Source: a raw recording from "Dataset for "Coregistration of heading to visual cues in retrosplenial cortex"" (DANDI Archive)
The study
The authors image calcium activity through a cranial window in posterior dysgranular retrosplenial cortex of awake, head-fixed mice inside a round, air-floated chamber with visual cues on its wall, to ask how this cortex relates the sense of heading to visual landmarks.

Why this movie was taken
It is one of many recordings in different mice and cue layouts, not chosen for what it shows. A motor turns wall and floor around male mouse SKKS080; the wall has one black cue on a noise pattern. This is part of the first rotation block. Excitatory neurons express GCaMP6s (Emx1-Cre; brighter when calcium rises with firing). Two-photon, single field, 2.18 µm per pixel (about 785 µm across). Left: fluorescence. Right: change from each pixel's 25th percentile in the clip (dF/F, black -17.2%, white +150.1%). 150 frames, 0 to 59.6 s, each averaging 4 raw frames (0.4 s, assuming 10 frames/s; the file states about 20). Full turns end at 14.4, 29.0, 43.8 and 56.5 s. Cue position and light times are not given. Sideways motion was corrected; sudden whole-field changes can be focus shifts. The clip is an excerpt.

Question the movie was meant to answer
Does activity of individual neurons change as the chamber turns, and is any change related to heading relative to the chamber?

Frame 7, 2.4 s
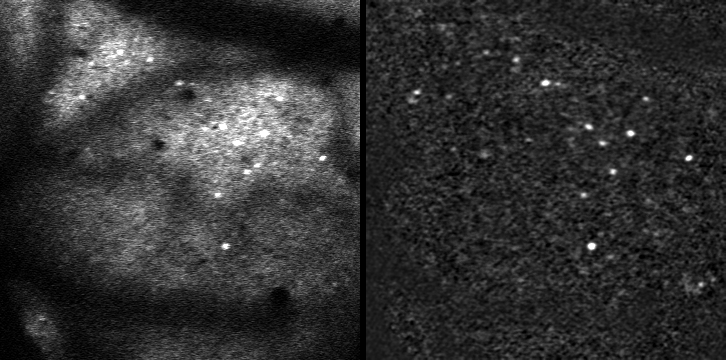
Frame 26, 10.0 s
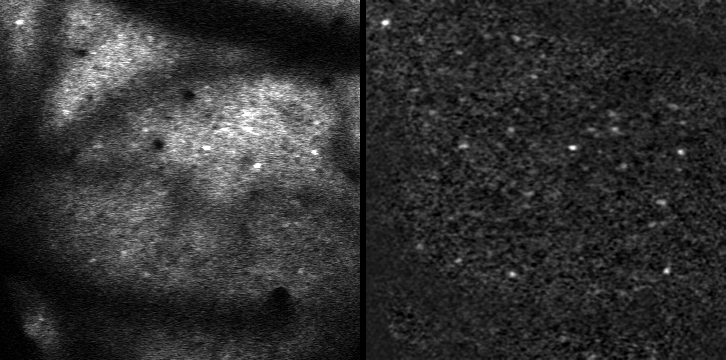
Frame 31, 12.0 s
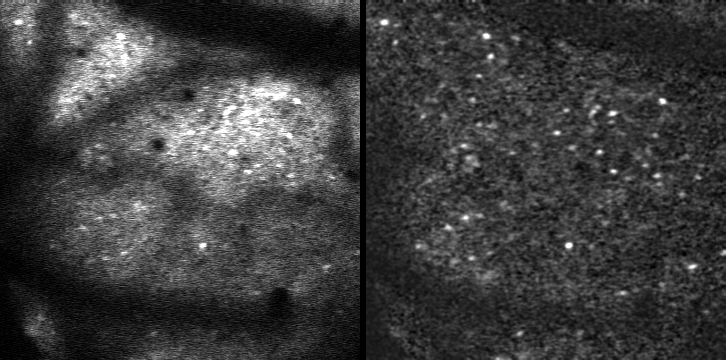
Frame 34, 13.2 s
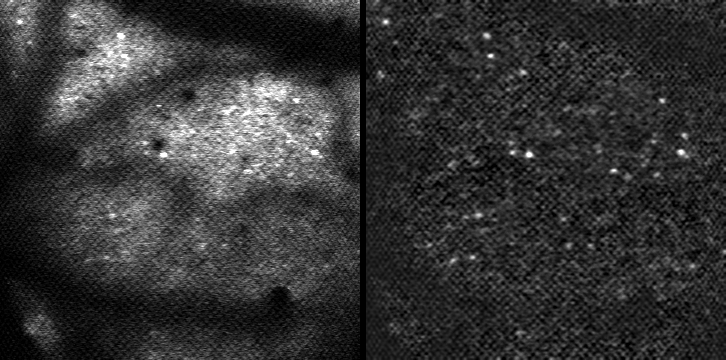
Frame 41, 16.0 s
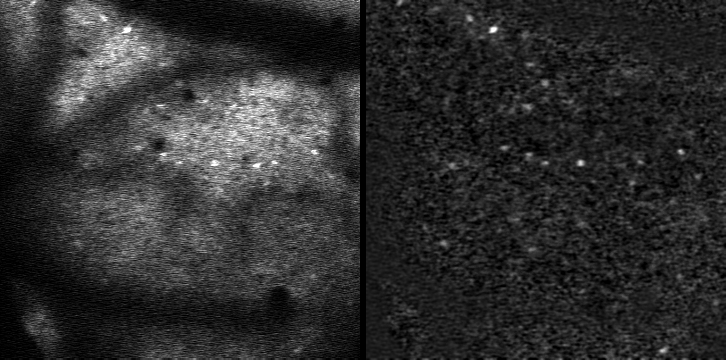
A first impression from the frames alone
The neuron with the long 30.8–34.8 s response fired just as long at nearly the same chamber angle on the first turn. My summary treated the 4 s response at 30.8–34.8 s as a one-off. On the contact sheets the dimmer-tissue neuron strong at 1.6–4.8 s lies at the same place to within a few µm, so it is very probably the same cell. Both episodes begin about 1.5–2 s into a turn, last 3–4 s, span the chamber's slow stretch and end about 5–6 s into the turn. GCaMP6s flashes elsewhere in the clip usually halve in about 1.2 s, so sustained firing is likelier than slow decay. A broad heading or cue-view field, or a response to slow rotation, would fit. The cell is not evident at this angle on turns 2 and 4, nor by 3.1 s into turn 5, so the response is conditional.

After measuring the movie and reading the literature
A brain cell's matching angle does not repeat
One mouse brain cell lit up twice at nearly the same chamber angle, but over two recordings it fired near that angle on only 3 of 10 passes and also at other angles, so chance or occasional firing is likelier than a steady sense of direction.

The tests that would settle this, the full block and the animal's behaviour, were not available, and one test ran against my reading. Within the main clip, signal between 320 and 35° exceeds every one of 149 circular shifts; but the window came from those events, and pooled with the second recording p is 0.06.

Seen: one soma, the same place to about 0.3 µm, rises abruptly at 1.6 s and 30.8 s, both at an interpolated heading of 323°. It responds on 2 of 5 passes, the fifth incomplete.

The episodes were not equally long. In pixels that never clip, turn 1 is a burst halving in about 0.8 s with a small second bump, while turn 3 re-rises until 34.0 s. The slow stretch came after the onsets, and turn 2 slowed without a response. A weak event at 220-244° was missed.

The key test is rec_16005610, the same field. Heading labels are shared: matched cells' tuning agrees best at zero offset and far better than shuffled pairings. The same cell fires there from about 103° and about 23°, so only 1 of 5 passes has any signal in the window, starting late. In total it fires near that angle on 3 of 10 passes. Four strong onsets do not cluster significantly (p 0.27), though four events give little power.

Could the match be luck? Nine of 29 long-event pairs match within 10°; eight belong to four ROIs, three truly heading-locked, and one is this cell, with 1.7 expected. This cell's reliability is not significant in either clip, while other cells pass clearly.

Cause is untested. The cell follows the population in the main clip (r 0.50, but 0.28 without the two events), not in 610 (-0.11), and stays silent at 2 of 6 and 4 of 4 population peaks. State may contribute but is not shown.

Processing: averaging four frames and interpolating 1.5 s headings cannot create a soma-sized flash but makes the angles look more exact than roughly 12-15°. Display clipping lengthened turn 1. The excerpt, a third of the raw frames, selects which turns are seen. A single plane cannot exclude focus loss on silent passes. Seconds depend on the assumed 10 frames/s.

The source paper reports 14.2% reliable heading cells; by an analogous test this neuron joins the rest. Active retrosplenial cells without reliable tuning are known (PMC5557927). What remains is one cell's history. A conditional broad field stays possible, about 20-25%; onsets clustering near 320-40° over the full block would support it.

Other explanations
1. Weak, conditional heading or cue-view field (about 320-40°): about 25%. For: 3 of 4 strong onsets lie within a 60° span; main-clip window test; pooled p 0.06. Against: 7 of 10 passes empty (one incomplete), onsets at 103° and 214-220°, 610 alone p 0.66, reliability not significant in either clip.
2. Behavioural state or population bursts as the driver: untested directly, no behaviour supplied. For: r 0.50 with the other ROIs in the main clip, 0 of 134 shifts as high; 0.28 with the two events removed; 14 other ROI onsets near 30.8 s (95th percentile; 11 near 1.6 s, 79th). Against: r -0.11 in 610, and the cell is silent at 2 of 6 population peaks in the main clip and 4 of 4 in 610. It may contribute but is not shown to cause the firing; it could accompany the best explanation or rival 1.
3. Slow rotation or angular velocity: under 3%. Onset precedes slowing; one 610 event is at 33°/s.
4. Artefact (motion, focus, repeated frames, two cells): under 5%. Ring flat and centroid identical, no identical consecutive frames, frame-to-mean correlation at least 0.981; the field brightens about 16% at 30.8 s while this soma rises from about 80 to 183 grey levels. Focus loss on silent passes is not excluded, as the resting cell is nearly invisible.
5. Slow decay instead of sustained firing: plausible for much of turn 1, not turn 3, where unclipped pixels re-rise at 32.0-32.4 and 33.6-34.0 s.

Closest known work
Nearest: PMC10082791 (opened, source): same cortex, set-up and data; reliable heading cells versus cells that fail split-trial reliability. What is left as new is only this single cell's history over 10 passes, which is a case, not a new kind.
PMC5557927 (opened in passages): mouse retrosplenial two-photon; many active cells without place-cell character, and place cells need their peak in the field on only one third of trials. Treadmill, not rotation.
PMC7438634 (opened in passages): locomotion modulates single retrosplenial neurons; no chamber rotation.
PMC8823706 (opened in passages): most retrosplenial units carry angular head velocity (224/359) and 36/359 head direction; AHV depends on vestibular input, here held constant.
PMC10932540 (opened in passages): coordinated retrosplenial-thalamic head direction; no intermittent single cells in the passages.
PMC9761682, PMC6124005, PMC11399390: not opened, search result only.

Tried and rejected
Rejected: slow-rotation trigger; two neighbouring somata; a differing heading zero between recordings; a shared ensemble starting at both events (no other detected ROI had onsets within one frame of both). Weakened: population bursts as the driver (silent at 2 of 6 and 4 of 4 peaks). Came out against my reading: main-clip window test, 0 of 149 shifts as high, pooled p 0.06.
Not runnable here: running, pupil or video; the remaining 1,350 of 1,950 raw frames; raw unaveraged deconvolution; z-position; stopping or reversing the chamber.

